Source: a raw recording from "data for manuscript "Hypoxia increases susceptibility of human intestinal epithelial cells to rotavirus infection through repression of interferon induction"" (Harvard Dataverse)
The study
The authors compare rotavirus infection of human intestinal epithelial cells in normal oxygen (normoxia) and low oxygen (hypoxia), and consider the interferon response.

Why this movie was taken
It is the normoxia control, paired with a hypoxia movie. It shows one field of a live monolayer, probably T84 cells (inferred), exposed to rotavirus (inferred). Single panel: grey is transmitted light with relief contrast; green/cyan is fluorescence, inferred to report rotavirus infection. Fluorophore, strain, dose and oxygen level are not recorded. About 1.36 µm per pixel, so the field is roughly 1.1 by 0.95 mm. There are 47 frames, from 1 h to 24 h on the authors' clock (presumably after infection), inferred to be 30 min apart; times are good to about 30 min. Frames 2, 8, 14, 20, 26, 32, 38 and 44 are black because those time points are missing, not because of any event. It is the authors' rendered overlay with the time label and scale bar cropped off; the brightest green may be saturated, so intensity is not quantitative.

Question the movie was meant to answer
In normal oxygen, does green signal appear in the monolayer, and if so when, where and in how many cells?

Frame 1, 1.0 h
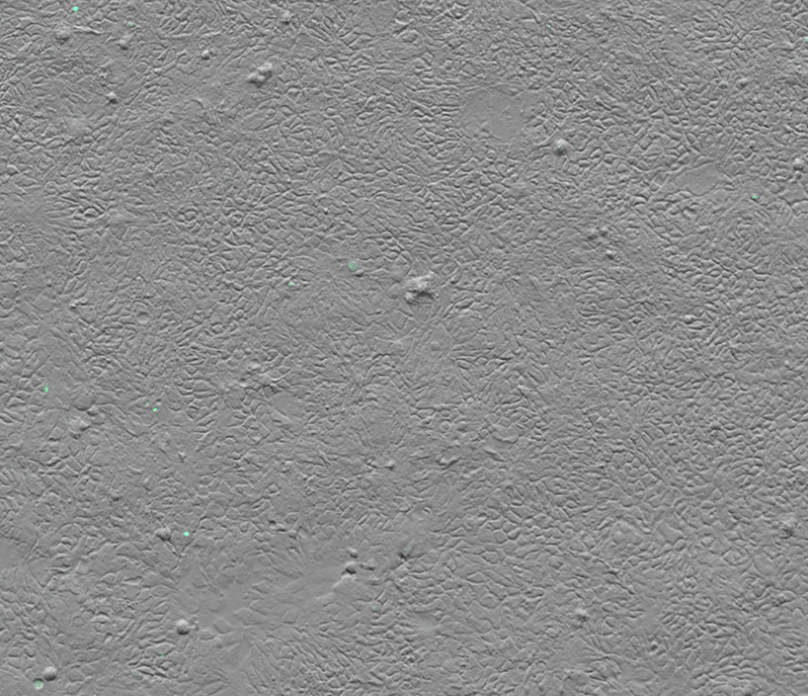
The epithelium here is a confluent sheet of human intestinal cells, probably T84, packed edge to edge so that their borders stand out in relief. Such cells normally form a barrier sealed by tight junctions. Smoother patches with faint borders probably hold flatter, more spread cells, though small gaps can't be excluded, and the few round bodies, single or clumped, are probably dying or shed cells lying on the sheet.

Rotavirus is known to enter enterocytes, lose its outer capsid and transcribe its double-stranded RNA genome inside the particle. Viral proteins then build viroplasms, where genomes are copied and new particles assembled. Infected cells can sense viral RNA and secrete interferons that protect neighbours, while rotavirus NSP1 blunts this response. The fluorescence, inferred to report infection, should therefore show how many cells become productively infected in normal oxygen, and when; interferon itself is not visible.

At 1 h the sheet looks intact and essentially uninfected by this readout. Only about ten scattered specks fluoresce, most much smaller than a cell and at least one on a rounded body. Viral protein synthesis has barely had time to begin, so these are more likely autofluorescent debris or dead cells than early infection. They set the background for later frames.

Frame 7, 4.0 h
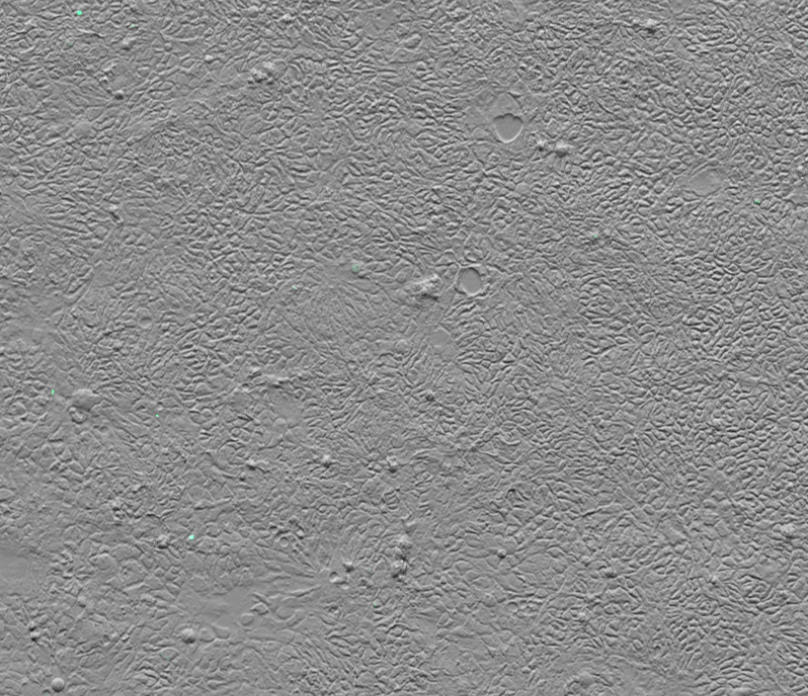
The epithelium still shows no productive infection by this readout at 4 h: no cell in the sheet has filled with fluorescence, and the signal remains in a few small specks, one of them new at about 2.5 h. In other rotavirus systems viral proteins usually become detectable within several hours of entry (a virus-encoded reporter appears at about 8 h in MA104 cells [PMC11854656]), so cells may be infected but below detection. The fluorescent rounded body seen at 1 h only fades, and by 4 h it has slipped to the edge of the field beside its dark neighbour. Steady fading is the opposite of ongoing synthesis and supports reading these specks as background.

The monolayer itself is changing. More cells round up, singly and in small clusters, probably through ordinary shedding or death, although some could be dividing. Two sharply rimmed, rounded areas, each several cells wide, also open: one beside the central clump by 3.5 h, another inside a formerly smooth patch by 4 h. Their shading is opposite to that of the raised bodies, suggesting gaps or fluid-filled cavities. Local detachment or trapped transported fluid could produce them; neither area fluoresces, so nothing ties them to infection.

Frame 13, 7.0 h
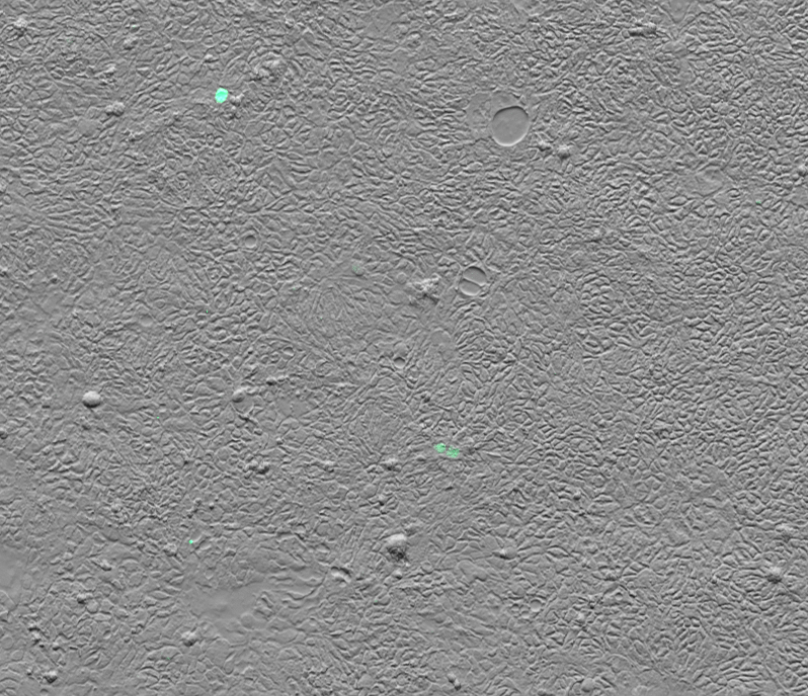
The first cells in the epithelium now appear to be making enough viral protein to detect, which suggests productive infection. A cell-sized body beside a rounded cluster is already fluorescent by 5 h, then brightens and broadens. Its compact shape means a dead cell that settled there can't be excluded, but its steady gain fits ongoing synthesis.

Two touching patches within the sheet are more convincing: they are barely visible at 6.5 h and clear at 7 h, with no rounding. They may be neighbours, recent daughters or one unevenly filled cell. Their near-synchronous onset argues against one having infected the other. Only two or three cells among probably thousands are positive, so detectable infection is still rare. Three of the early specks vanish and others dim, consistent with debris or bleaching autofluorescence rather than viral synthesis.

The sharply rimmed areas persist, the upper one widening to roughly 50 by 55 µm, and smaller ones open elsewhere. A ridge now crosses the central one, perhaps a strand of cells or a partition between cavities. None fluoresces, so infection still doesn't explain them.

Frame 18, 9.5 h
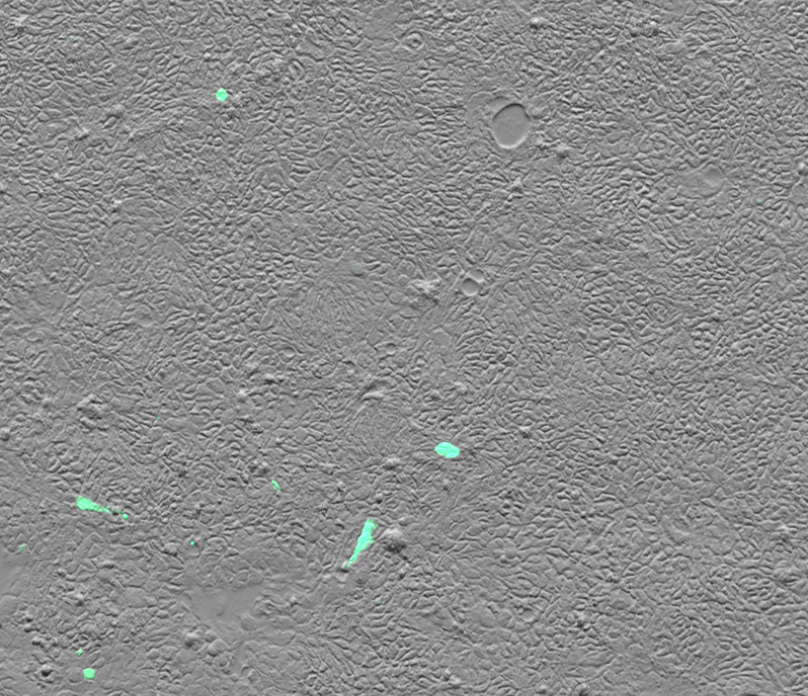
More of the epithelium's infected cells are crossing the detection threshold, one at a time. The touching patches fill into two bright lobes still divided by a thin seam at 8 and 8.5 h, and only merge by about 9.5 h, which favours two adjoining cells over one. A cell that reaches about 80 µm in length, beside a rounded cluster, goes from faint at 8.5 h to brightly filled at 9 h. A tapered cell with a thin tail is faint at 9 h and filled at 9.5 h; a compact body, first faint at 8.5 h, also fills, and a small sliver appears. Such rapid filling suggests abundant viral protein synthesis, though display saturation exaggerates it.

The new positives are scattered and don't border the earlier ones, which favours separate initial infections with different lags. Spread through the medium can't be excluded. The extended shapes are probably flattened cells or processes threading between neighbours, with no sign yet of virus-induced rounding. The earliest compact body has not only stopped growing but lost about a fifth of its fluorescent area since 7 h, so it may be dying or dead.

The central cavity, now split by its ridge, shrinks. This reversibility fits fluid pockets or gaps closing, and it does not fluoresce.

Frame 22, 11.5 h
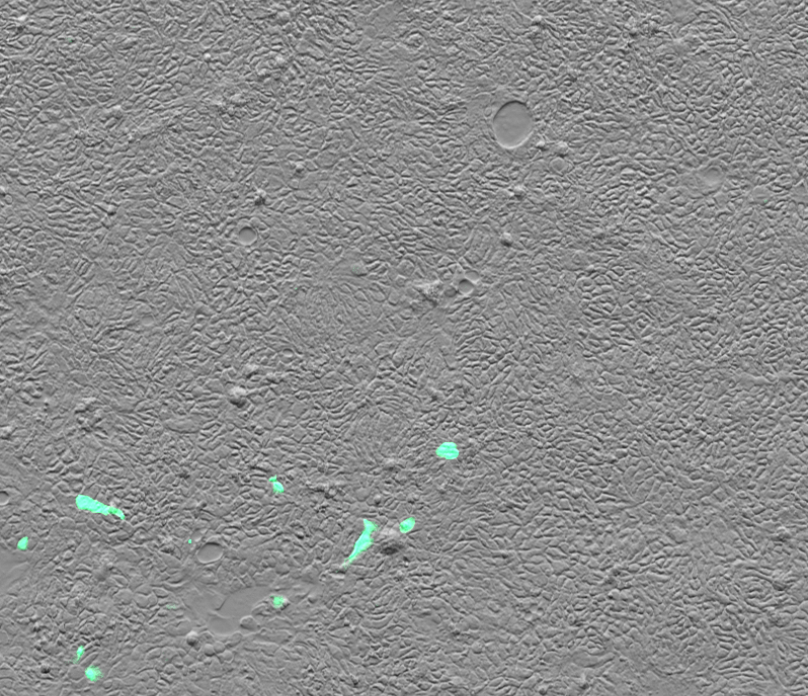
The epithelium's infected cells keep building up viral protein, while new ones cross the detection threshold sporadically. Three small positives, including the sliver, have broadened since 9.5 h, and the tapered cell's tail fills in. A new positive is faint at 10 h and bright by 11 h, across the rounded cluster from the long cell; another appears by 11 h beside the large smooth patch. About nine sites are now positive, so detectable infection remains rare. The new positive near the long cell lags it by only about 1.5 h, and that cell is still intact. In MA104 cells new virus was released only when infected cells died [PMC11854656], so slower primary infection is likelier than spread.

The earliest compact body vanishes between 10 and 11 h, after shrinking slowly by about a quarter since 7 h. Shrinkage followed by abrupt loss fits a dying cell that detaches or lyses; whether it was infected remains uncertain.

Non-fluorescent rounded cells and two new cavities also appear by 11 h, and the smooth patch gains a sharper edge, probably reflecting local detachment or fluid pockets unrelated to infection.

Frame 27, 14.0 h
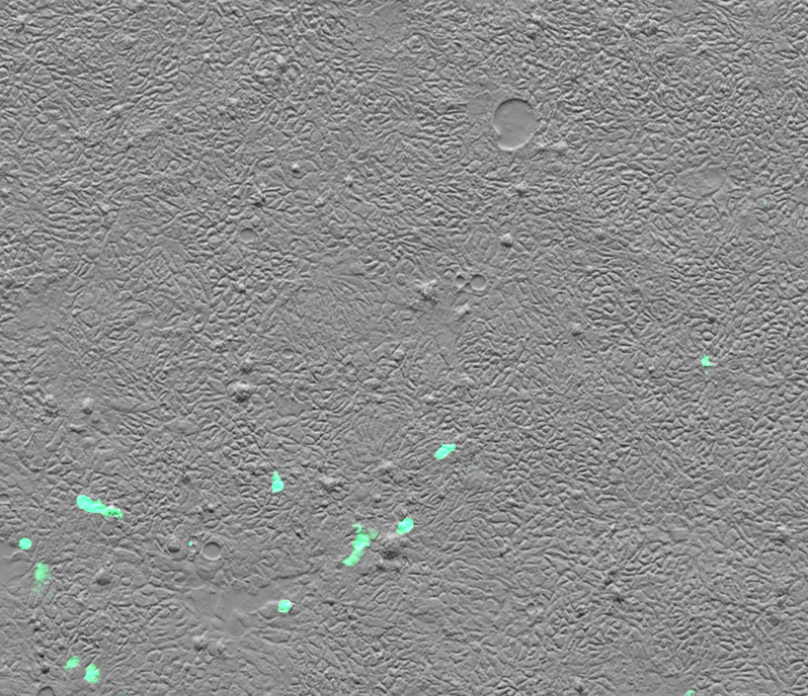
The epithelium's infected cells are starting to change shape, the first hint of virus-induced damage. The long cell beside the rounded cluster dims at its upper end from 12.5 h, and by 14 h it has lost its thin tail and become shorter and ragged. The touching patches lose about 40% of their fluorescent area between 12 and 13 h, leaving one narrower body and a bright fragment about 40 µm away, so one of a pair may have broken up. The positive by the smooth patch becomes compact and round. Rotavirus is known to alter actin and tubulin as it raises cytosolic calcium [PMC3474729], which could cause such retraction; ordinary extrusion or death is also possible.

New positives still appear singly: one several hundred µm from any other is faint at 12.5 h and clear by 13 h, and another is faint at the lower edge at 13 h and clear at 14 h. A diffuse, streaked body also appears about 50 µm from an older positive between 13 and 14 h, perhaps a secondary infection or a loose, moving cell. About twelve sites are positive, still very few.

The upper cavity gains an indentation and the smooth patch loses its sharp edge, both without fluorescence.

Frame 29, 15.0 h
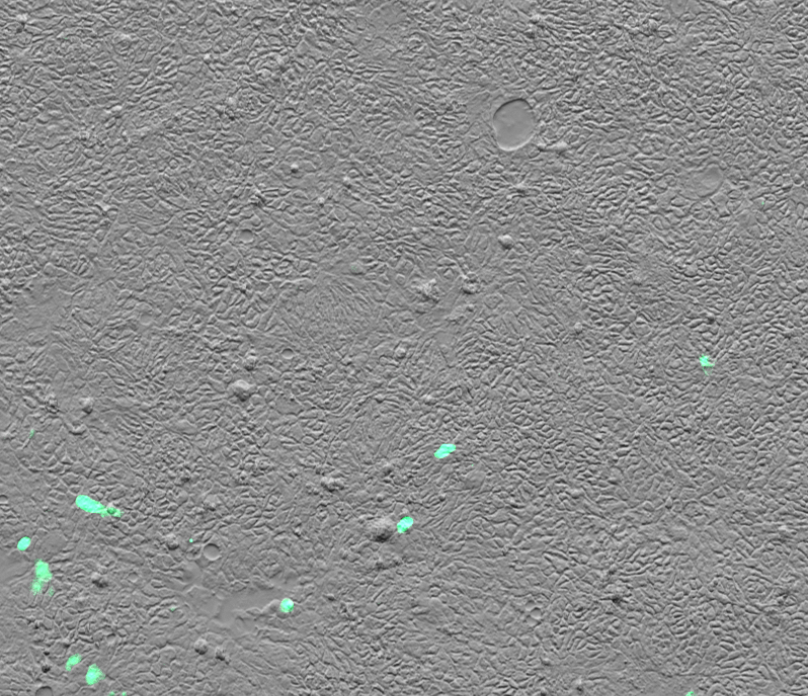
The epithelium is now losing infected cells about as fast as new ones become detectable. The long cell that had shortened and frayed disappears between 14 and 14.5 h, some six hours after it first fluoresced, and a small wedge-shaped positive goes between 14.5 and 15 h. This supports reading the earlier retraction as terminal damage. Neither leaves an obvious hole, which fits extrusion with neighbours closing beneath. Lysis with leakage of the fluorescent protein would also erase the signal, and half-hour sampling can't separate them. Either route could release virus, but no ring of new positives has appeared around the lost cells.

The streaked body stays in place and becomes brighter and better defined, favouring a cell filling with viral protein over loose debris. A new positive emerges at the lower edge, leaving about eleven sites.

The central cavities collapse by 14.5 h and raised, non-fluorescent cells now occupy the area, again consistent with transient fluid pockets or closing gaps.

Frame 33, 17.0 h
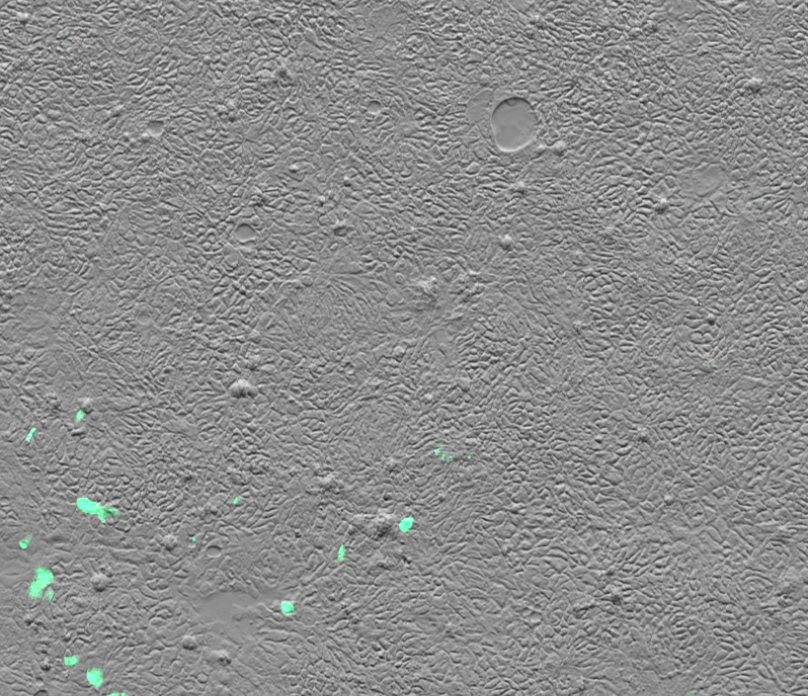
The epithelium is losing infected cells in different ways while new ones keep appearing. The surviving body of the former touching pair puts out wisps at 16 h and is a few scattered specks by 17 h, which fits membrane rupture or apoptotic fragmentation better than shedding intact. The isolated positive fades to almost nothing in that same hour, about four hours after it became clear, and a compact one near the streaked body shrinks to a remnant. Relief at these sites still shows no obvious hole, so neighbours or residual cell bodies probably keep the sheet covered.

A faint trace beside a rounded cell at 16 h is clear by 17 h, and a nearby sliver lengthens. Two further positives appear by 17 h close to lost cells: one about 35 µm from where the long cell went some 2.5 h earlier, and a small one about 55 µm from the wedge-shaped cell lost by 15 h. In MA104 cells a second round becomes visible 2–4 h after an infected cell dies [PMC11854656], so both fit local spread, although slow primary infection remains possible. The streaked body broadens, perhaps by recruiting a neighbour.

Cavities still open elsewhere without fluorescence.

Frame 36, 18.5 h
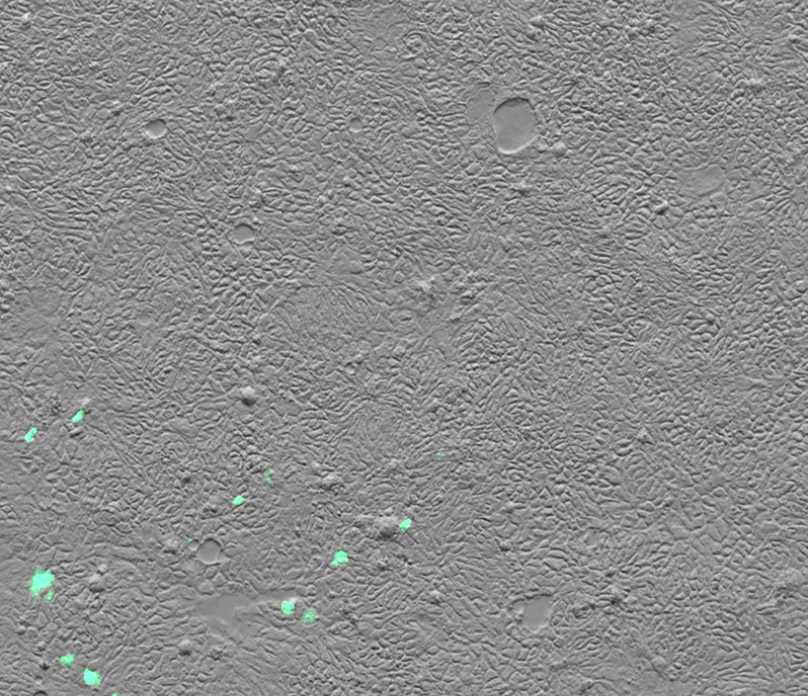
The epithelium keeps losing infected cells and gaining new ones, so about twelve sites remain positive, nearly all in the same region of the sheet. A large elongated cell retracts its frayed end by 17.5 h while still bright, then is gone by 18 h with no clear hole. Its abrupt loss fits extrusion or lysis better than gradual protein decay. The compact remnant near the streaked body also goes, and the fragmented cell fades to traces.

A new positive about 35 µm from the rounded cell by the smooth patch is faint at 18 h and clearer at 18.5 h. That older cell became positive roughly seven hours earlier, so local spread is plausible here, although delayed primary infection remains possible. Another faint positive appears at 18.5 h almost where the wedge-shaped cell was lost some 3.5 h before, and about 50 µm from the small positive that arose nearby by 17 h. On one side of the rounded cluster the newer positive broadens, probably through continued viral protein synthesis, while the older one across it shrinks by about a third. Interferon could limit spread, but this movie cannot show that.

Two non-fluorescent cavities widen, still without a visible link to infection.

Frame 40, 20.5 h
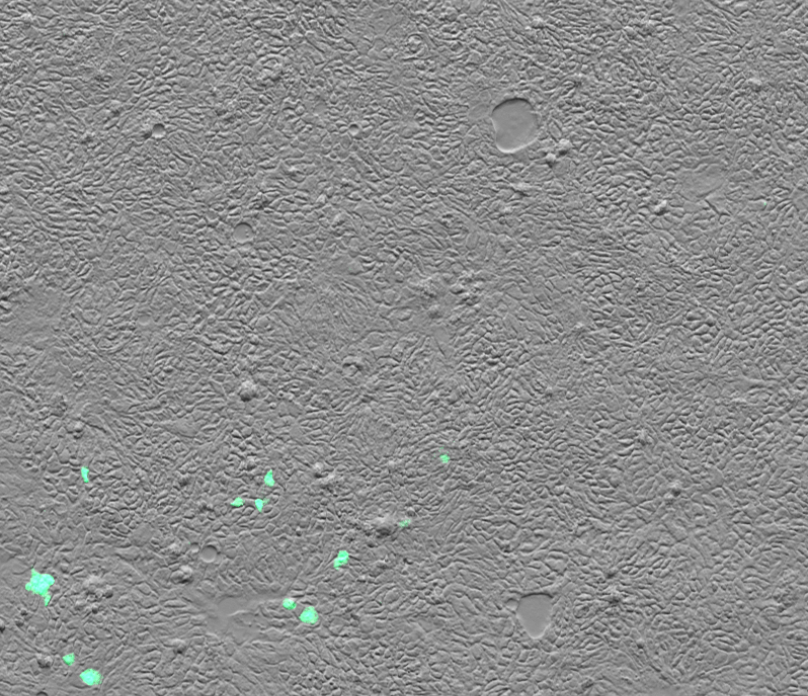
The infected cells are still being lost about as fast as new ones become detectable, leaving about twelve sites in the same region. Two neighbouring positives, one against a rounded cell, are bright at 19 h and gone by 20 h without clear holes, consistent with extrusion or lysis. By contrast, the older positive beside the rounded cluster dwindles gradually, as it has since about 17 h, which fits slow shrinkage or leakage better than sudden loss.

Replacements appear nearby. A pinpoint at 19 h is a cell-sized positive by 20 h, about 50 µm from where the elongated cell was lost at 18 h. The site of the fragmented cell shows a compact positive again, perhaps an adjacent newly infected cell. Elsewhere, a faint positive fills and a third cell joins it and its older neighbour, making a trio within about 50 µm. Their onsets, roughly 1.5 h apart, seem too close for each to have infected the next. All three lie within about 60 µm of the wedge-shaped cell lost by 15 h, so virus from that cell could have reached them together; shared late exposure from the medium would look similar.

By the smooth patch, the younger cell enlarges as its older neighbour shrinks, probably continued viral synthesis beside late damage. Two small non-fluorescent cavities narrow.

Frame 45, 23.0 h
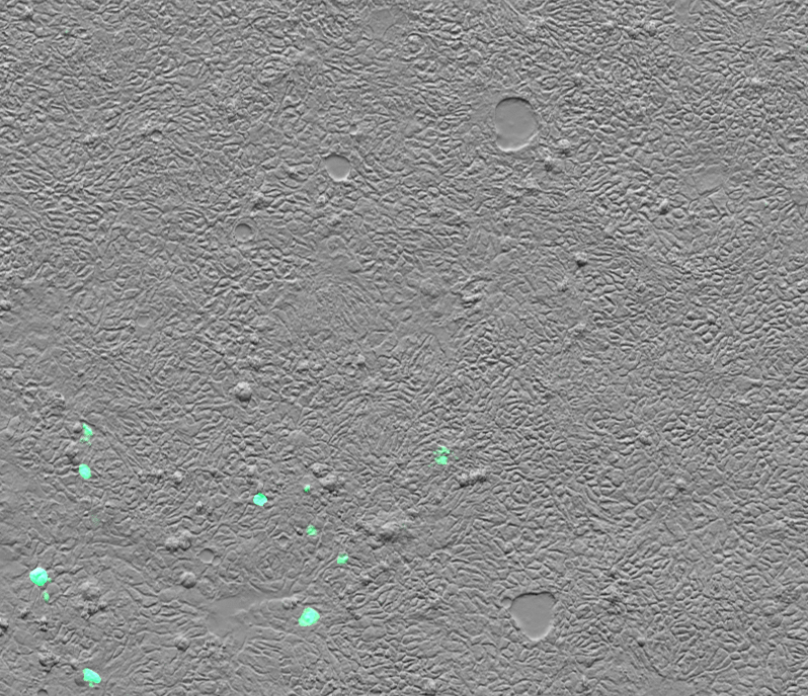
The infected cells continue to turn over at low numbers, with about eleven sites positive at 23 h. The largest positive retracts its projections between 20.5 and 21.5 h and by 22 h covers about half its former area while staying bright, with a small fragment left beside it. This is the clearest case yet of rounding in a living-looking, protein-filled cell, and fits cytoskeletal collapse or early extrusion.

Losses come in several forms. The trio breaks up: one cell drops to a trace by 21 h and another is gone by 23 h, while the survivor fills and rounds. The older positive beside the rounded cluster fades out, and the older cell by the smooth patch disappears after 22 h, roughly eleven hours after detection. Near the lower edge, fluorescent fragments appear at 21.5–22 h and a long-standing small positive is gone by 23 h, yet its compact neighbour, positive since 8.5 h, persists. Infected cells therefore last for very different times.

A cell beside a rounded body becomes positive by 22 h and brightens, about 25 µm from a cell lost by 20 h; two small positives, each within about 65 µm of a surviving positive, are clear by 23 h. Late, second-round infection is plausible, but no expanding focus forms. A non-fluorescent cavity opens elsewhere, again without an infected cell nearby.

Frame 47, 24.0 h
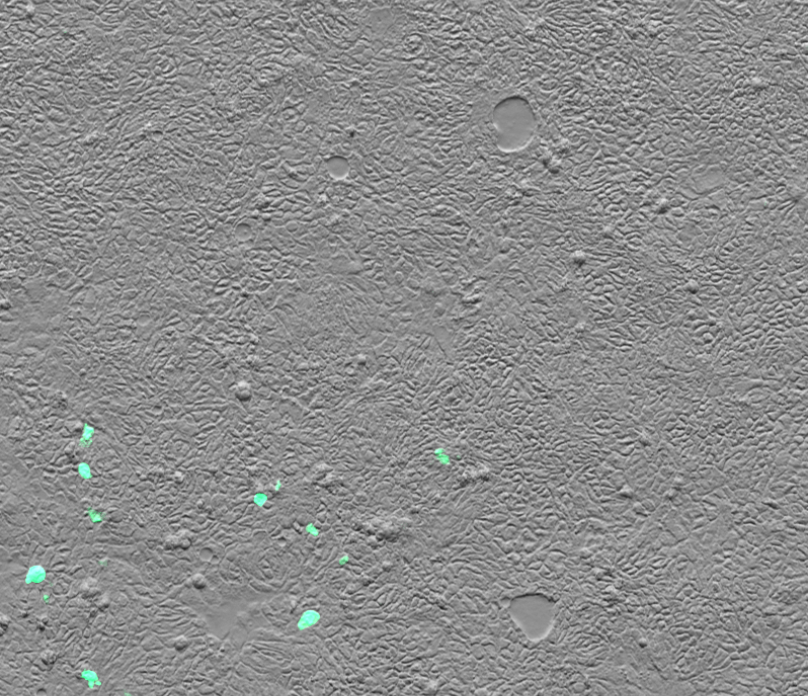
By 24 h the epithelium still carries only about a dozen clearly infected cells among probably thousands, with gains and losses continuing. One cell goes from barely detectable at 23 h to clear at 24 h, close to where the elongated cell was lost by 18 h, fitting accumulating viral protein in a neighbour. A small positive vanishes by 23.5 h, and another appears by 24 h beside a compact survivor of the trio. That could be a new infection nearby or a displaced fragment. The retracted cell that had been the largest positive becomes smoothly rounded yet stays bright, supporting cytoskeletal collapse before loss. The compact cell near the lower edge puts out bright, bleb-like protrusions, another sign of late damage.

In normal oxygen, then, detectable infection starts at about 5–7 h and stays rare, confined mostly to one region with no expanding focus. Low effective dose, uneven cell susceptibility, loss of released virus or interferon could each explain this; in T84 cells endogenous type III interferon does limit rotavirus spread [PMC9472630]. The movie can't distinguish them, nor show oxygen's effect without the hypoxia pair. Most of the sheet remains intact, and its cavities still show no link to infected cells.

